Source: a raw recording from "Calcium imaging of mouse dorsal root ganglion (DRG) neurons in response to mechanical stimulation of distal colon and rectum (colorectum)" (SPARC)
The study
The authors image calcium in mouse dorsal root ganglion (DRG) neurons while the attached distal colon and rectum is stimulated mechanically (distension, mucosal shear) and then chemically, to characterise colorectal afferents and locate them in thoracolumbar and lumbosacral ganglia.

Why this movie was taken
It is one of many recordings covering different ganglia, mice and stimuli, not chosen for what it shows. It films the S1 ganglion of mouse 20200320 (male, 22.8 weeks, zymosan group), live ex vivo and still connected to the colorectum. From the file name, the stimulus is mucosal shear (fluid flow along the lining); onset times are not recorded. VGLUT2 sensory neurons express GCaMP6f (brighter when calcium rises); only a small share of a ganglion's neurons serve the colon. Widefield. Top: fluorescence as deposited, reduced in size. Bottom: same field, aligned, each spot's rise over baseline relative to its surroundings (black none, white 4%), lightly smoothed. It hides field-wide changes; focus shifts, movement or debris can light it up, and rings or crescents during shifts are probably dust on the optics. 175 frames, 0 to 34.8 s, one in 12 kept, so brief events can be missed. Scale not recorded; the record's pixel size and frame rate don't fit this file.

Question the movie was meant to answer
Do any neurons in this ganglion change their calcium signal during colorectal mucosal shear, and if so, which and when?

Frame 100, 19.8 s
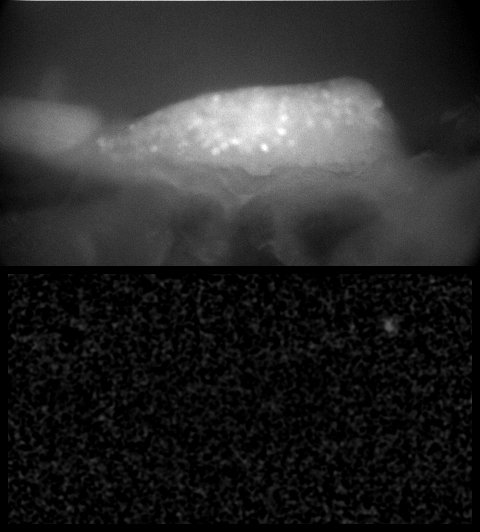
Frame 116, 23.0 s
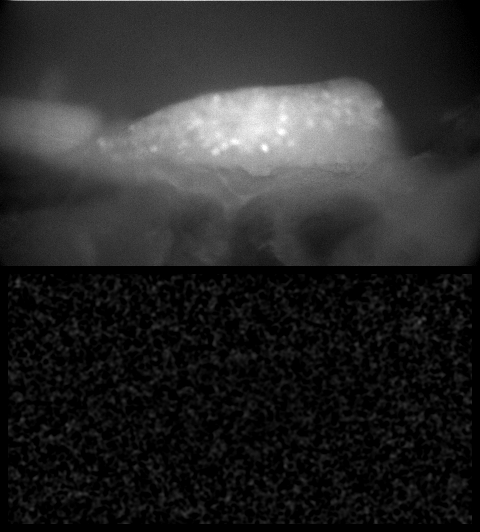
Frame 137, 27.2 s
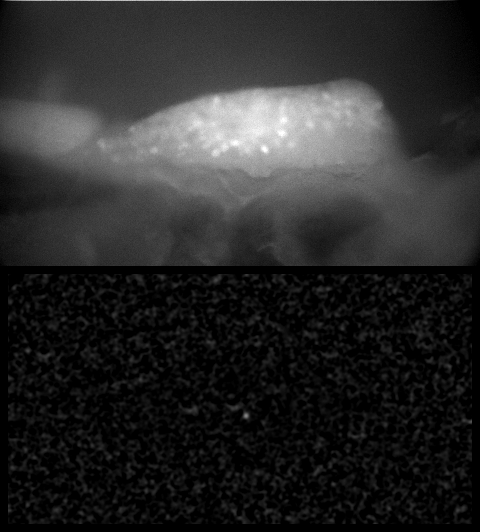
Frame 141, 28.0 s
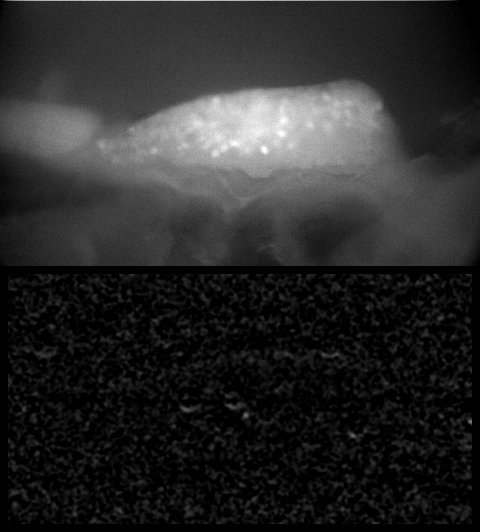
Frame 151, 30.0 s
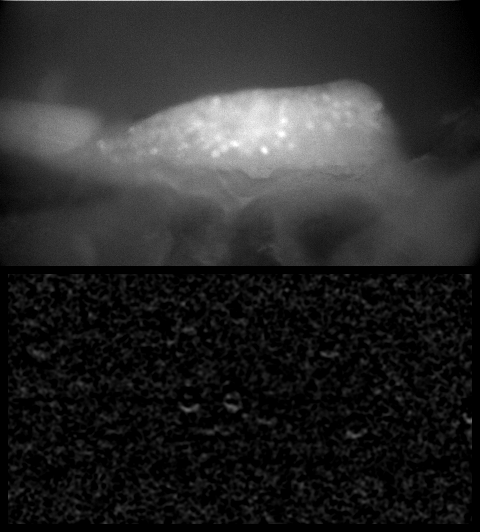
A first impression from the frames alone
One neuron shows a single slow, held calcium rise late in the presumed flow period. Seen: a compact, filled spot emerges from the grain at about 23-24 s, is clear at 24.8-27.2 s, weakens from about 27.4-28 s and is lost by about 30.6 s. In the aligned map it stays in one place while the dust arcs appear beside it at 27.2-27.8 s, so it is fixed to the tissue. The larger tug at 5.4 s produced no filled spot there, so movement alone is a poor explanation. Known: mucosal afferents can respond to luminal flow. Inference: if the shifts at 5.4 and 27.2 s mark flow on and off, this cell was recruited about 17 s into flow and declined as flow ended, as a slowly recruited shear afferent might. A spontaneous train would fit equally well, and a focus change may have contributed to the fall.

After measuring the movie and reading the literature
One nerve cell brightens late during gut flow
One sensory nerve cell slowly brightened about 17 seconds after fluid apparently began flowing through the attached mouse gut and faded after the flow apparently stopped, but this was seen in one of two flow recordings of that ganglion, so a link to the flow is not shown.

One neuron in one movie shows a slow, held calcium rise. It leaves baseline at about 22.6 s, reaches half-height at 24.0 s, stays up to about 27.5 s and is half gone by 29.2 s. The rise is 2 to 4% of local fluorescence in the raw frames, with a flat surrounding ring, and is the strongest compact change in the ganglion, 12.5 SD against 5.1. Smoothing and frame-skipping did not make it, though skipped frames hide whether the plateau is a spike train.

It is unlikely to be optical. Nothing moved while it rose, and of five neighbouring somata none had a similar peak, though one drifted by about 1%. When the tissue jumped about 2.6 px the spot moved 1.86 +/- 0.24 px. A cruder centroid test, uncorrected for drift, had favoured the camera frame, so this point is strong but not spotless.

What cannot be tested comes before any claim about cause: flow times were not recorded, no stimulus-free recording or second trial at this focal plane was available, and colonic origin is unproved. The flow window, 5.2 to 27.2 s, is inferred from tissue displacement here and from matching disturbance in two other shear movies. On that clock the cell started 17 s into flow and began to fade as it ended.

In the only testable repeat, the other S1 shear movie, the site reached z 2.1, while copies of one-third size reached 4.9. That plane is different, so defocus could hide a response. An earlier scan placed its best, sub-threshold match at nearly the same time, 21.0 against 21.6 s; this is a weak hint for flow. The distension movies could not test the cell.

Activity unrelated to flow exists here, in the two spots that I examined. One in the same ganglion peaks 17 times in the two S1 shear movies, 6 outside the window where 6.3 would be expected by time alone. One in an L1 ganglion is held high before the window opens. Against my reading, the target itself was never seen active outside the window.

In this kind of preparation spikes above 0.5 Hz sum into a raised baseline, so a few seconds of firing would look like this. Spontaneous calcium transients in DRG neurons are in print. The passages read in the nearest papers do not describe late recruitment, and their 3%-in-200-ms rule would tend to miss it.

I conclude that the rise is real and its timing measured; its cause is open. Ongoing firing is likeliest, about 55%, with flow-driven activity at about 37%. Full-rate data and repeated, time-stamped flow at this plane would decide.

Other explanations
1) Flow-driven, directly (late shear afferent) or indirectly (contraction, released mediator), about 37%. For: the single rise lies inside the presumed window of 5.2-27.2 s and the fall starts at its end; the window is marked by tissue displacement here and by pulsation in Lyr1 over the same interval and jitter in L1; distension steps of about 5 s support the time base (5-s steps). In the earlier matched-filter scan the best, sub-threshold alignment in Lyr1 started at 21.0 s against 21.6 s here, score 0.76 against a null median of 0.65, and the Lyr1 map flickers weakly near 24-27 s. Against: that hint is only z 2.1 on low-displacement frames; latency about 17 s; one trial. No displacement mark appears at 22-24 s, which weakens but does not exclude an indirect trigger. 2) Focus, movement or dust, about 5%: opposed by the stationary rise, stable sharpness and the drift-corrected displacement test; the crude centroid test went against me. 3) Debris settled on the tissue, or non-neuronal signal, about 3%: the visible debris travels outside the ganglion; expression is restricted to the VGLUT2-Cre lineage.

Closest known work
Nearest: PMC6513768 (opened, passages plus a long stretch): the same kind of ex vivo mouse preparation, VGLUT2/GCaMP6f, luminal shear and distension. S1 colorectal afferents: 19.7% mucosal, 34.8% LT and 45.5% HT muscular. Transients usually recover in 1-2 s and sum into a raised baseline above 0.5 Hz, so a held rise is what a spike train should look like. Fig. 3C caption: a typical shear response. What is left as new: only the timing of one rise, about 17 s into presumed flow; no delayed recruitment in the passages read. PMC7991386 (opened, passages): shear-evoked spikes usually below 2 Hz; same difference. PMC11017743 (opened, passages): spontaneous calcium transients in mouse L4 DRG in vivo after CFA, mostly blocked by lidocaine; 7.9% of neurons active in saline controls by its algorithm. Differs: GCaMP6s, somatic inflammation, in vivo. PMC3791392 (opened, passages): ongoing calcium transients in mouse colonic spinal afferent endings under maintained stretch; endings, not somata, and stretch, not flow.

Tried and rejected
Dust or focus origin: opposed by the displacement test and lack of a matching event in neighbours, though the crude centroid test disagreed. First Lyr1 matched filter: recovered full- and half-size copies above the 95th percentile but not third-size, and its null maximum (3.24) exceeded even the full-size copy (3.17); the low-displacement spatial test is more sensitive, although its 6-9 s window is noisy (5 frames, SD 1.02) and injections were made only at 24-27 s. In the main movie's own matched filter control sites reached 2.78 against 3.24 for the target. Small rise during the third step in both distension movies: at the 70th-84th percentile of controls, with dust patterns crossing the tissue, so neither counted nor excluded. Spot at (178,155) firing near 33 s in Lyr2 distension: a different site. Edge flicker at (164,102) in L1: bright-dark doublet at the tissue edge, not used. L2 shear: no held spot as strong; top 2.2 s-mean peak 63 at (187,54) near the tissue edge. Projection or excerpting: the map smooths in time and hides field-wide change, and one frame in 12 cannot resolve single spikes, so the smooth plateau may be a train; but the rise is also in the unsmoothed raw frames, so processing did not create it.

